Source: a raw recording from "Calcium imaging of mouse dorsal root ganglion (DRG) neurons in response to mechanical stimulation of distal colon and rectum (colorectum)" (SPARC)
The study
The authors keep mouse colorectum, spinal nerves and DRGs connected ex vivo, in Krebs solution at 32-34°C. They stimulate the colorectum mechanically (distension, fluid shear along the lining), then chemically, to characterise colorectal afferents and map them across ganglia.

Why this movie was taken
It is one of many routine recordings, not chosen for what it shows. It is an L6 ganglion of mouse 20200826 (zymosan group; sex and age not given). VGLUT2 sensory neurons express GCaMP6f (brighter when calcium rises). The stimulus, read from the file name, is probably graded distension (15 to 60 mmHg); onset times are not recorded. Only a small share of the neurons serve the colon. Left: widefield fluorescence, reduced in size. Right: the same field, aligned, showing each spot's rise over baseline relative to its surroundings (black none, white 30%), lightly smoothed; it hides field-wide changes, and movement, focus shifts or debris can light it up. Rings or crescents during shifts are probably dust. There are 175 frames, one in 7 of 1225, so brief events can be missed. No time stamps (complete recordings of the series last about 30-35 s); scale not recorded.

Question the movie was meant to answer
Do any neurons in this ganglion change their calcium signal during the probable distension, and if so, which, when and how?

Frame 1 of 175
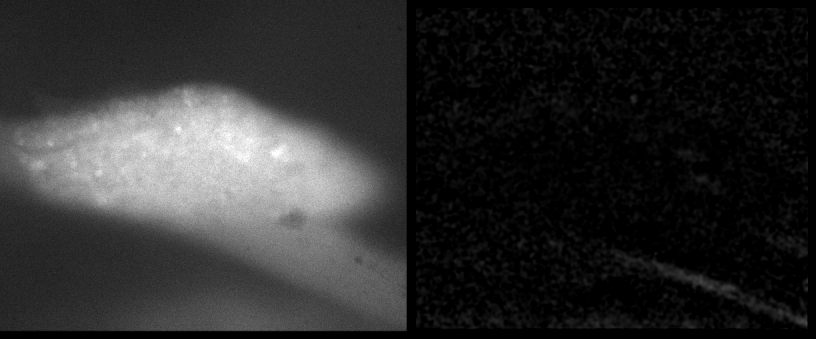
The L6 dorsal root ganglion houses the cell bodies of sensory neurons, each with one axon branch reaching the periphery and another entering the spinal cord. A few of these neurons serve the colorectum. When the gut wall is stretched, mechanically gated channels in their endings depolarise the membrane and spikes travel toward the cord. Spikes that invade the soma open voltage-gated calcium channels, so GCaMP6f should brighten within a fraction of a second and fade over about a second or more as calcium is pumped out. Graded distension would probably recruit low-threshold afferents first and high-threshold ones later; zymosan, used elsewhere to sensitise colorectal afferents, could lower those thresholds.

At present the ganglion looks quiet. VGLUT2 neurons fill it with a diffuse resting glow, blurred by out-of-focus cells, and small bright somata stand out mainly toward the tapered end, with a few in the middle. These probably express more GCaMP6f, hold higher resting calcium or lie in focus; brightness alone does not show firing. The rise map has no convincing soma-sized signal. Its faint streak follows the edge of the attached nerve or root, suggesting slight tissue displacement rather than axonal calcium.

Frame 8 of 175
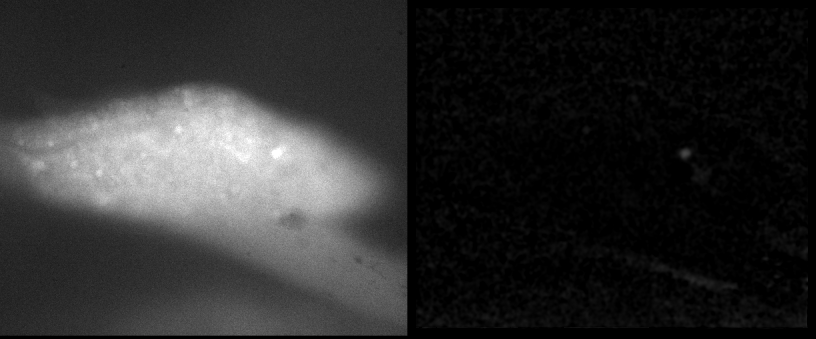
Two neighbouring neurons toward the blunt end of the ganglion have probably changed their calcium, on different time courses. The already bright soma there climbs steadily through the interval and is now the strongest spot on the rise map, at about 6%. Such a climb would fit repeated spikes adding calcium faster than the cell clears it. Just beside it, a broader, dimmer patch rose first, weakened, partly recovered and is fading again. It may be a deeper, out-of-focus neuron firing separate short bursts.

Both were changing before the ganglion moved. Only in the last two frames does the tissue begin to slide, by roughly half a soma width so far, and the nerve-edge streak fades with it, which supports reading the streak as displacement. Other bright somata keep their contrast, so a general focus change is unlikely to explain either signal. The slide could be the gut tugging on the nerve as it starts to fill. If so, these first signals preceded the stretch and are more likely spontaneous. Neither cell can yet be called a colorectal afferent.

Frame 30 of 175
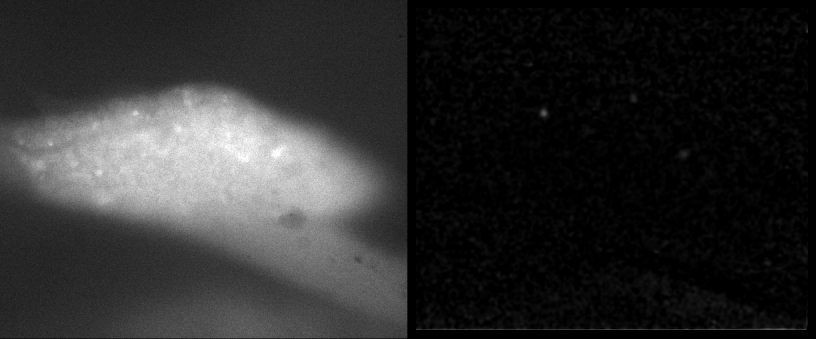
A third neuron, near the ganglion margin in the tapered half, has probably begun sustained firing. The tissue finishes sliding, by about one small-soma width, and then stays put. As it settles, this inconspicuous soma rises from nothing to about 10% over ten sampled frames (roughly 2 s if the recording runs the usual 30-35 s), then holds and eases slightly. GCaMP6f would fade over that time after a single burst, so calcium is probably still entering. A slow rise and hold at a fixed position is hard to explain by movement, and fits a slowly adapting afferent if the slide marks stretch of the gut.

The blunt-end bright soma peaks early, falls to a faint remnant, then partly recovers. Its broader neighbour gives separate pulses three to five frames apart, under 1 s each, before going quiet. Such pulses suggest rhythmic short bursts, and since they began before the slide they are probably spontaneous. A diffuse patch at the widest part of the margin rises after the slide, flickers and fades, and a small spot beside it appears at the end. A cell near the tapered tip shows a brief, weak rise.

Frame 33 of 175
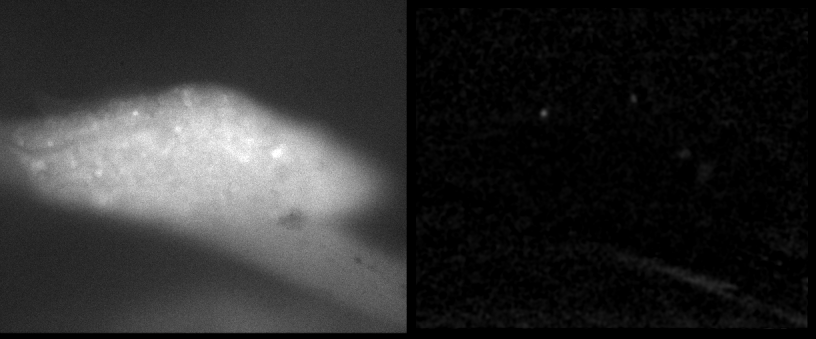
A fourth neuron, the small soma at the ganglion's widest margin, probably fires briefly. Its rise strengthens to about 5% and is already easing in the last frame, while the diffuse patch beside it is silent, so the two look like separate cells. The sustained neuron in the tapered half stays up at nearly 8%, consistent with calcium still entering as spikes continue.

The ganglion then slides back toward the position it had at the start, and the nerve-edge streak returns with it. If the earlier slide marked stretch of the gut, this return would mark its release, after about 26 sampled frames, or close to 5 s at the usual recording length. Both compact marginal somata were up before the tissue moved, so they are better explained by calcium than by displacement.

At the blunt end, the bright soma dips and partly returns, and its broader neighbour is faintly back. Both changes are small and overlap the movement, so neither counts as new firing. Without a pressure record, a link to distension is still a guess.

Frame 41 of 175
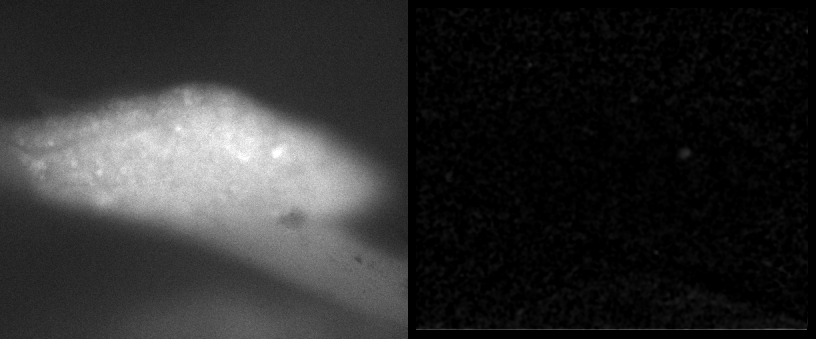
The sustained neuron in the tapered half probably stops firing as the ganglion returns to its starting position. Its signal halves within about three sampled frames and reaches baseline on the rise map after about seven, roughly 1.2-1.4 s at the usual recording length. This is a believable pace for pumps and buffers clearing calcium. The tissue stays nearly still through most of this decline, so displacement does not explain it. The fourth neuron's brief signal clears sooner, within about three frames. If the return marks release of the gut wall, the tapered-half cell behaves as an afferent that fires while the wall is stretched and stops when it relaxes.

The blunt-end bright soma goes silent, then begins to rise just before the ganglion slides out again in the last two frames, and it is now the clearest signal. Because it started first, the new slide alone does not explain it, and it is probably a spontaneous burst or a cell with another target. Its broader neighbour flickers once.

The second slide goes the same way as the first, about seven frames after the return, which suggests a repeated stimulus.

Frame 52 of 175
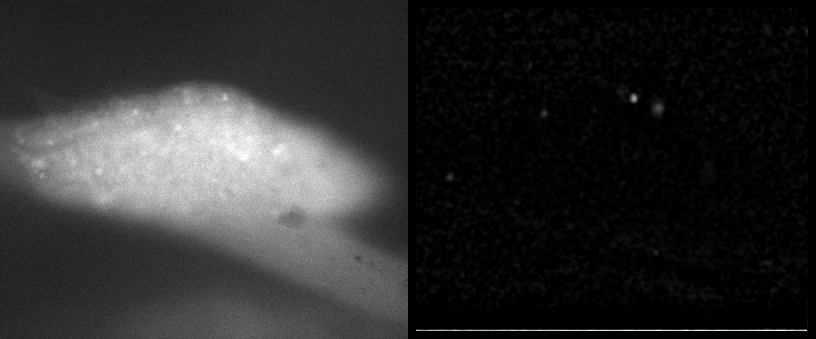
A group of neurons along the margin becomes active almost together, just after the ganglion slides out for the second time. Signal appears within about two sampled frames, roughly 0.4 s at the usual recording length, in the third and fourth neurons, the diffuse patch beside the fourth and two newly clear somata. One of these lies slightly nearer the blunt end, the other near the tapered tip. The fourth climbs over about 2 s to become the strongest, near 13%, as continuing spikes would produce, while its diffuse neighbour peaks and fades. The blunt-end bright soma declines and reaches baseline late in the interval.

The tissue is already in place when most of this climb occurs, and several compact bright somata elsewhere keep almost the same contrast. Calcium therefore explains the rises better than focus or tilt. Rapid recruitment of several cells after a repeated tug suggests a shared mechanical drive. A higher pressure step would be expected to recruit more afferents, and only the third neuron had responded strongly during the first. The pressure itself is not recorded, so this remains an inference.

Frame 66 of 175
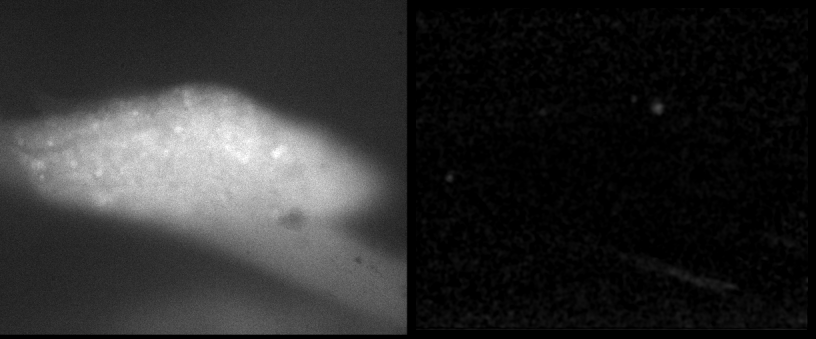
The neurons that became active together now fall out of step, so they probably adapt at different rates to the same drive. The fourth neuron's signal declines from about 13% to baseline over roughly 1.5 s at the usual recording length, while the ganglion stays in its displaced position. Its newer neighbour, just toward the blunt end, holds near 7% throughout, suggesting continued calcium entry. The third neuron eases only slightly until the last frames. The tip cell weakens, then recovers. Divergence at such close range, with the tissue still, is hard to explain by movement. If pressure is being held, the fourth behaves as an adapting afferent, and its neighbour and the third as slowly adapting ones.

In the last two frames the ganglion slides back and the nerve-edge streak returns, about 25 frames after this slide began, much like the first. The third neuron and the newer neighbour begin to fall as this happens.

The blunt-end bright soma rises in two short humps, then drops as the tissue moves. Its pattern does not follow the marginal cells, so a common drive is less likely for it.

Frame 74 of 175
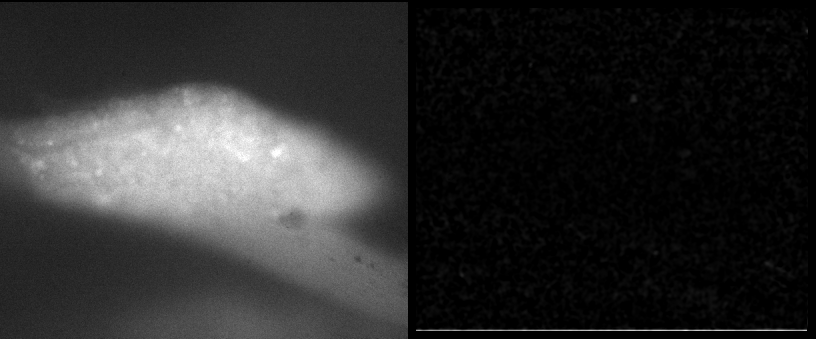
The last active neurons clear their calcium after the ganglion has returned to its resting position. The newer neighbour falls to half in about three sampled frames, roughly 0.6 s at the usual recording length, then dwindles more slowly without quite reaching baseline. The third neuron is nearly gone within three frames, and the cell near the tapered tip fades over about six. All of this happens while the nerve-edge streak stays strong and the tissue is almost still, so falling calcium explains it better than displacement or focus.

The near-joint offset straight after the return fits release of a shared stretch, with each soma clearing at its own rate. Adaptation alone is less likely, because the newer neighbour had held its signal up to that moment. The fourth neuron had already faded, so it had probably stopped firing earlier.

In the last two frames the ganglion slides out a third time, about eight frames after it returned, as regularly as before. A faint spot reappears in the fourth neuron with this slide, too weak and too close to the movement to count as firing.

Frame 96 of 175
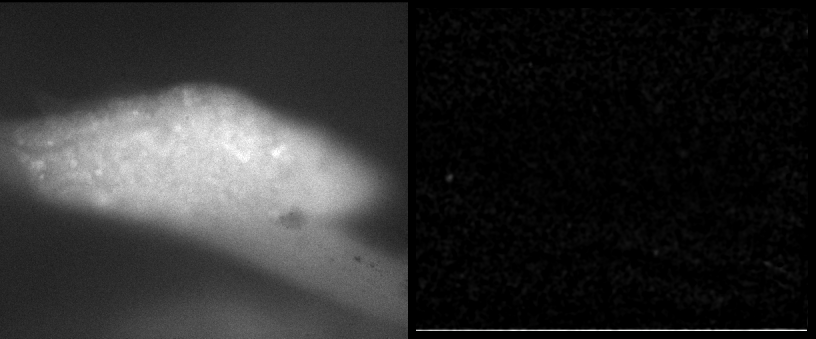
The marginal group responds only weakly this time, although the ganglion is displaced about as far as during the earlier joint activation and stays there throughout. The fourth neuron, its newer neighbour and the third each rise by only about 3-4% soon after the slide and then fade. The same tissue position therefore does not by itself make these cells look bright, which strengthens the case that their earlier signals were calcium. If the slide marks a pressure step, the afferents may have adapted after the previous one, or the gut wall may have been stretched less effectively.

The cell near the tapered tip is the exception. Its rise builds slowly to about 6% over roughly 3.5 s at the usual recording length and is still near 5%, as continuing spikes would produce. Nearby bright somata keep their contrast, so focus is an unlikely cause.

The diffuse patch at the widest margin gives two short rises, and the blunt-end bright soma gives three, the middle one lasting about five frames. With the tissue still, these are more credible as brief bursts, though they are small and follow no common pattern.

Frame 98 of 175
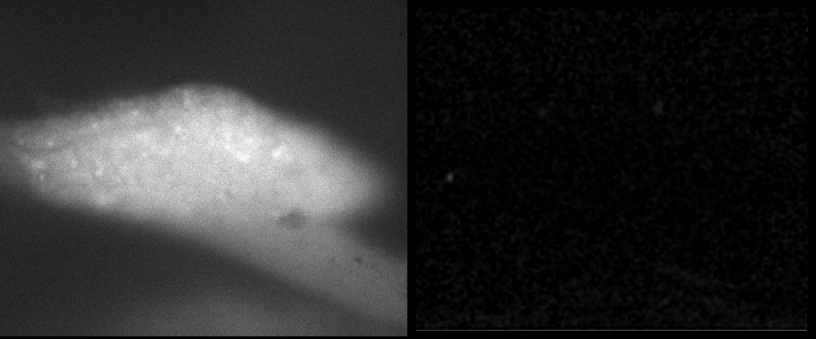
The neuron near the tapered tip probably keeps firing. Its soma stays up across all three sampled frames, about 0.4 s at the usual recording length, and is slightly stronger at the end, so calcium entry still seems to balance clearance.

At the widest margin, the newer neighbour of the fourth neuron strengthens over the two steps, to nearly 3%, and the third neuron, in the tapered half, rises to about 2%. Both cells took part in the earlier group activation. Their rises begin before the nerve-edge streak returns in the last frame, which mildly favours calcium over displacement, but both are small. The fourth neuron and the diffuse patch beside it stay dark.

In that last frame the ganglion starts to slide back toward its resting position, about 25 sampled frames after this slide began. If the slides mark pressure steps, the two neurons are starting to fire only as the step ends. Slow stretch of the gut wall or a late contraction could do this, and so could chance.

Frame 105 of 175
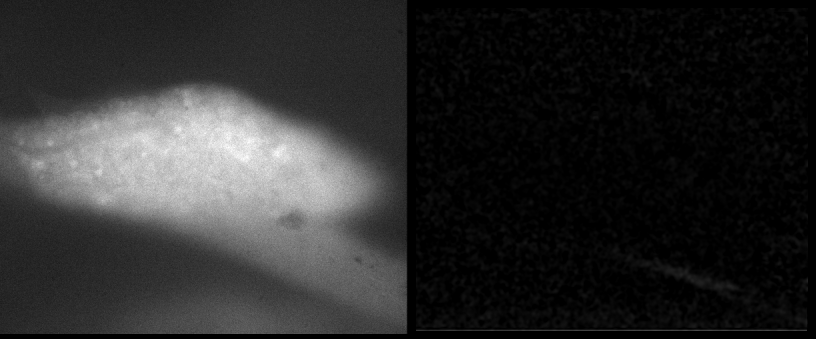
The neuron near the tapered tip probably stops firing and clears its calcium after the ganglion returns to rest, leaving no soma clearly above baseline. It holds its signal for the first two sampled frames, then falls steadily and is close to baseline by the end, roughly 1 s later at the usual recording length. That is a believable pace for pumps and buffers once spikes cease. The tissue finishes its return early in the interval and is nearly still while most of the fall takes place. Neighbouring bright somata also keep their contrast, so falling calcium fits better than displacement or lost focus.

The small signals in the newer neighbour and the third neuron peak within the first two frames, then vanish within about half a second. All three cells thus fade soon after the return, as the marginal group did the last time the ganglion slid back. Release of a shared stretch would explain both offsets. Because two of the three signals were weak, this instance is less convincing than the earlier one.

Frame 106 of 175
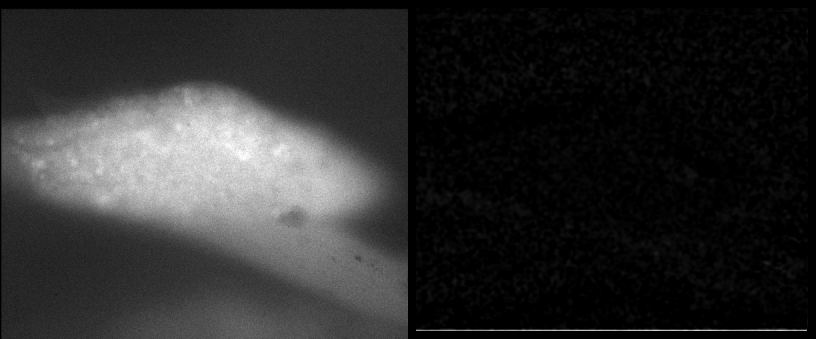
No neuron visibly starts firing in this single step, roughly 0.2 s at the usual recording length, but the ganglion lurches out of its resting position for the fourth time. It moves about two small-soma widths in one sampled frame, already farther than in any earlier slide. The nerve-edge streak largely disappears. Calcium in axons could hardly clear along a whole edge so fast, so the streak is displacement. A faint smudge near the blunt-end bright soma is close to the background flicker and coincides with the movement, so I would not count it as firing.

The four slides have begun 33 sampled frames apart, at frames 7, 40, 73 and 106, and each of the first three ended after about 25. Bath flow or vibration would rarely be so regular. A programmed stimulus fits better: in published work with this kind of preparation the colorectum was distended in four steps of 15 to 60 mmHg, 5 s each (PMC6513768), and 25 frames is about 4-5 s here. The gut probably tugs the nerve as it fills, so the movement may serve as an indirect stimulus marker.

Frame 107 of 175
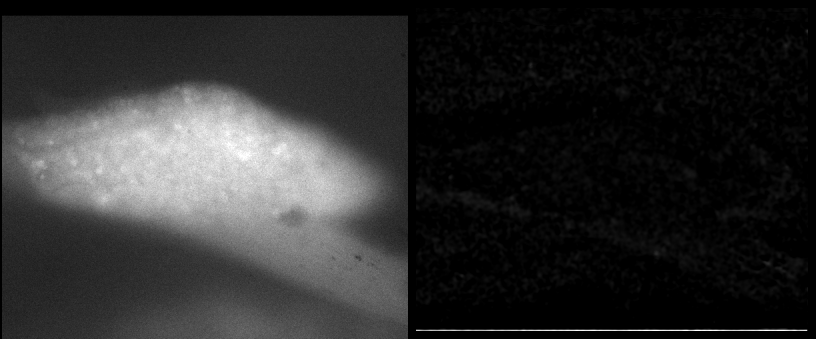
The ganglion keeps moving the same way and nearly reaches its new position, close to three small-soma widths from rest. If these slides come from the filling gut, this is the strongest pull so far, as a highest pressure step would give. The old nerve-edge streak does not return. Instead faint bands appear along the border of the tapered half and at the blunt end where ganglion meets nerve. Rises along several tissue borders at once fit displacement better than calcium spreading through axons.

The first neuronal response may be starting. The newer neighbour of the fourth neuron rises to about 2%, and the diffuse patch at the widest margin reaches about the same, while the fourth and third neurons are still dark. The step lasts only about 0.2 s at the usual recording length and the tissue is still moving, so on this frame alone displacement could explain both. Spikes from a freshly stretched wall would need only a few such steps to build a clear somatic calcium signal.

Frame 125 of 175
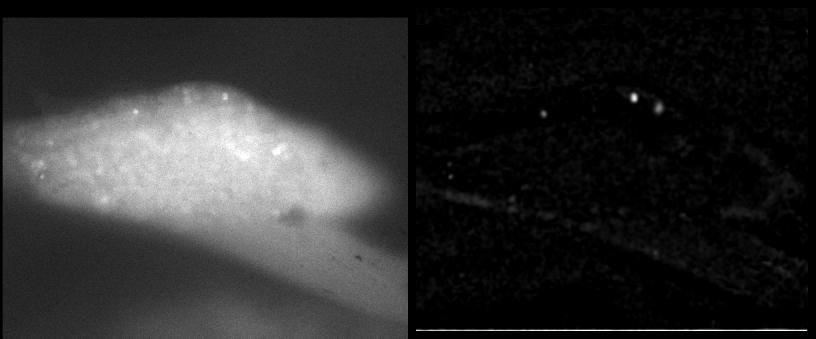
The same marginal neurons fire together again, just after the ganglion's largest slide, and this time most keep firing. Within about three sampled frames, roughly half a second at the usual recording length, calcium signal rises in the fourth neuron, its newer neighbour, the third neuron and the cell near the tapered tip. The fourth climbs for nearly 2 s to about 24%, dips slightly and holds above 19%. The neighbour reaches about 11% and the third about 7.5%, and both hold to the end. The tip cell peaks near 7% and declines, and the diffuse patch rises only briefly, so these two probably adapt.

The tissue is almost still after the first frames, while the fourth keeps climbing. Other bright somata lose a little contrast in this position, the opposite of what these cells do. Bands along the tapered border and blunt-end rim stay lit as displacement.

Recruitment of the same cells after another regular slide, with larger signals after the larger pull, fits afferents driven by a higher distending pressure. That the fourth now holds rather than fading suggests a stronger drive. The pressure and the cells' target were not recorded.

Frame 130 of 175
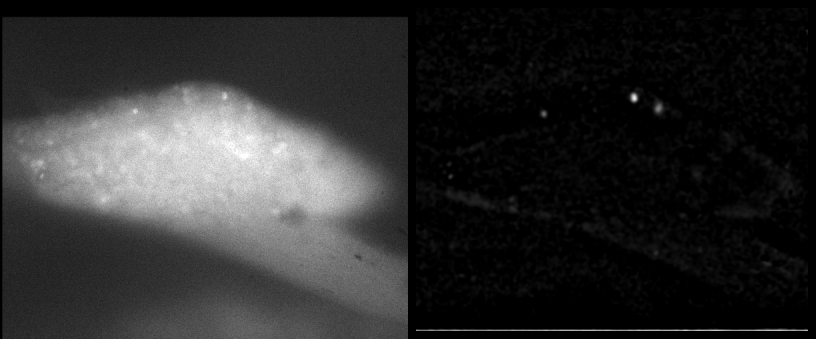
The three marginal neurons probably keep firing at a steady rate. The fourth neuron stays strongest, at 21-23%, while its newer neighbour and the third hold near 11% and 7% across about 0.9 s at the usual recording length. That takes the sustained phase to roughly 3.5 s. GCaMP6f would be expected to fade noticeably over that time if spiking had stopped at the plateau, so calcium entry still seems to match clearance. The cell near the tapered tip remains up at 3-4% but continues its slow decline, as an adapting afferent would.

The ganglion holds its displaced position throughout, so if the gut is pulling on it, pressure is probably being held too. Steady firing during a held pull is what slowly adapting stretch receptors would give. No further soma convincingly joins. The blunt-end bright soma dims in the raw view while the marginal cells barely change, so a small local tilt there would not explain their signals. Ongoing spontaneous firing could give the same plateau, but its onset just after the slide makes that less likely.

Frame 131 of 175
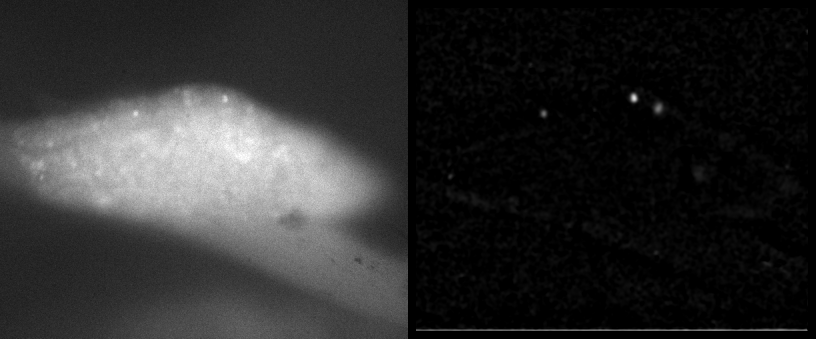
The three marginal neurons keep their calcium signal while the ganglion snaps back most of the way toward its resting position. The return covers more than two small-soma widths in one sampled frame, roughly 0.2 s at the usual recording length, about 25 frames after the slide began. It probably marks release of the pull from the gut. The fourth neuron, its newer neighbour and the third all stay up, changing by about a tenth or less. Signals that survive so large a movement are better explained by calcium in the cells than by their position. Calcium needs longer than one step to clear, so this persistence does not show that firing continues.

The bands along the tapered border and blunt-end rim weaken, as displacement should. Toward the blunt end, the broad, dim neighbour of the bright soma strengthens slightly. The raw view is blurred by the jump at the same moment, so I would not count it as firing. The cell near the tapered tip holds its weak signal.

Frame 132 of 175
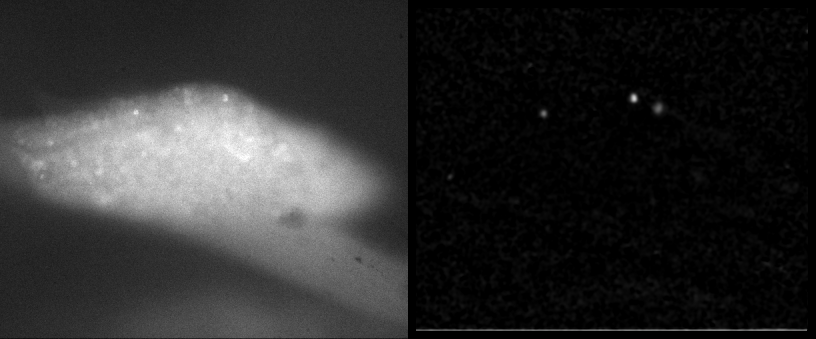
The marginal neurons have probably just begun to clear their calcium, now that the pull on the ganglion has ended. The fourth neuron and its newer neighbour each fall by about a tenth in this step, roughly 0.2 s at the usual recording length, while the third edges up. One step is too short to separate slowing from noise, but a drop in firing straight after release would start this way.

The ganglion hardly moves in this step, and the raw view sharpens after the blur of the jump. Somata through the middle and tapered half regain contrast without appearing on the rise map. The three marginal signals have therefore outlasted both the jump and the refocusing, so calcium explains them better than focus does. They also remain strong although the tissue is close to the position it held in the earlier, weaker slides, so displacement alone does not set their brightness.

The broad patch near the blunt-end bright soma loses about half its signal, and the tapered border band fades further. Only a faint spot remains near the tapered tip. No further neuron joins.

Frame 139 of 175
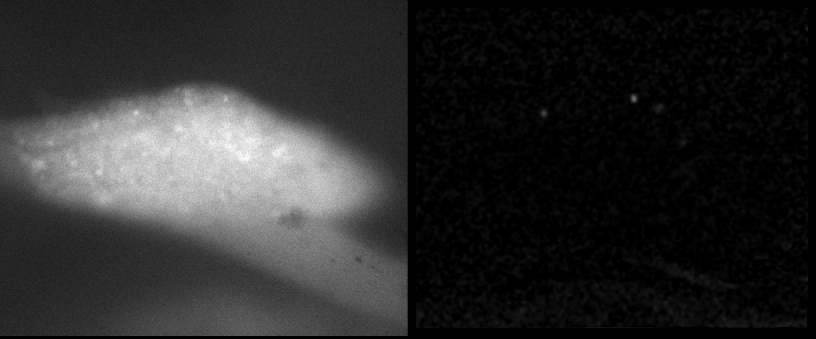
The three marginal neurons lose calcium together after the ganglion has snapped back, so their shared drive has probably ended. The fourth neuron halves within about four sampled frames, roughly 0.7 s at the usual recording length, then pauses before easing further, as a few remaining spikes could produce. Its newer neighbour falls smoothly to about a third of its level. The third declines more slowly and keeps over half of its signal, so it may still be firing. The tip cell reaches baseline. Most of this decline happens while the tissue creeps only a little, and other bright somata keep their contrast, so falling calcium fits better than focus.

The fourth had held its signal through the last slide, whereas in the earlier group activation it faded before the ganglion returned. Adaptation in this cell may therefore depend on how strongly the gut is stretched, rather than being a fixed property.

Late in the interval a faint patch appears beside the blunt-end bright soma, on its marginal side. It lies opposite the broad neighbour seen earlier and is probably a different cell or an out-of-focus one. The nerve-edge streak also creeps back, so movement may contribute to it.

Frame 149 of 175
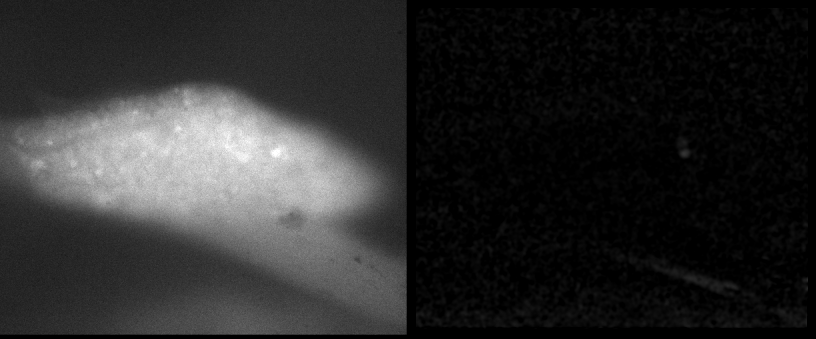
The three marginal neurons clear most of their remaining calcium. The newer neighbour reaches baseline over about six sampled frames, roughly 1 s at the usual recording length. The fourth fades more slowly, over about 2 s, to a faint remnant. The third dips, partly rebounds and is still faintly up at the end, so it may have fired once more. These smooth declines occur while the ganglion is nearly still in its resting range, a believable pace for GCaMP6f after the drive ends. When the ganglion last rested here, between the third and fourth slides, these cells lost the little signal they had, so the position itself does not light them.

Meanwhile the blunt-end bright soma rises to about 7%, brightens in the raw view and partly fades. A dim patch on its marginal side rises first, about 1 s ahead, and then holds. This patch is not the broad neighbour that pulsed at the start, which stays dark. The nerve-edge streak strengthens gradually alongside, so a slow drift in focus may contribute. If the gut has relaxed, this activity after release does not follow the stretch and is probably spontaneous or has another source.

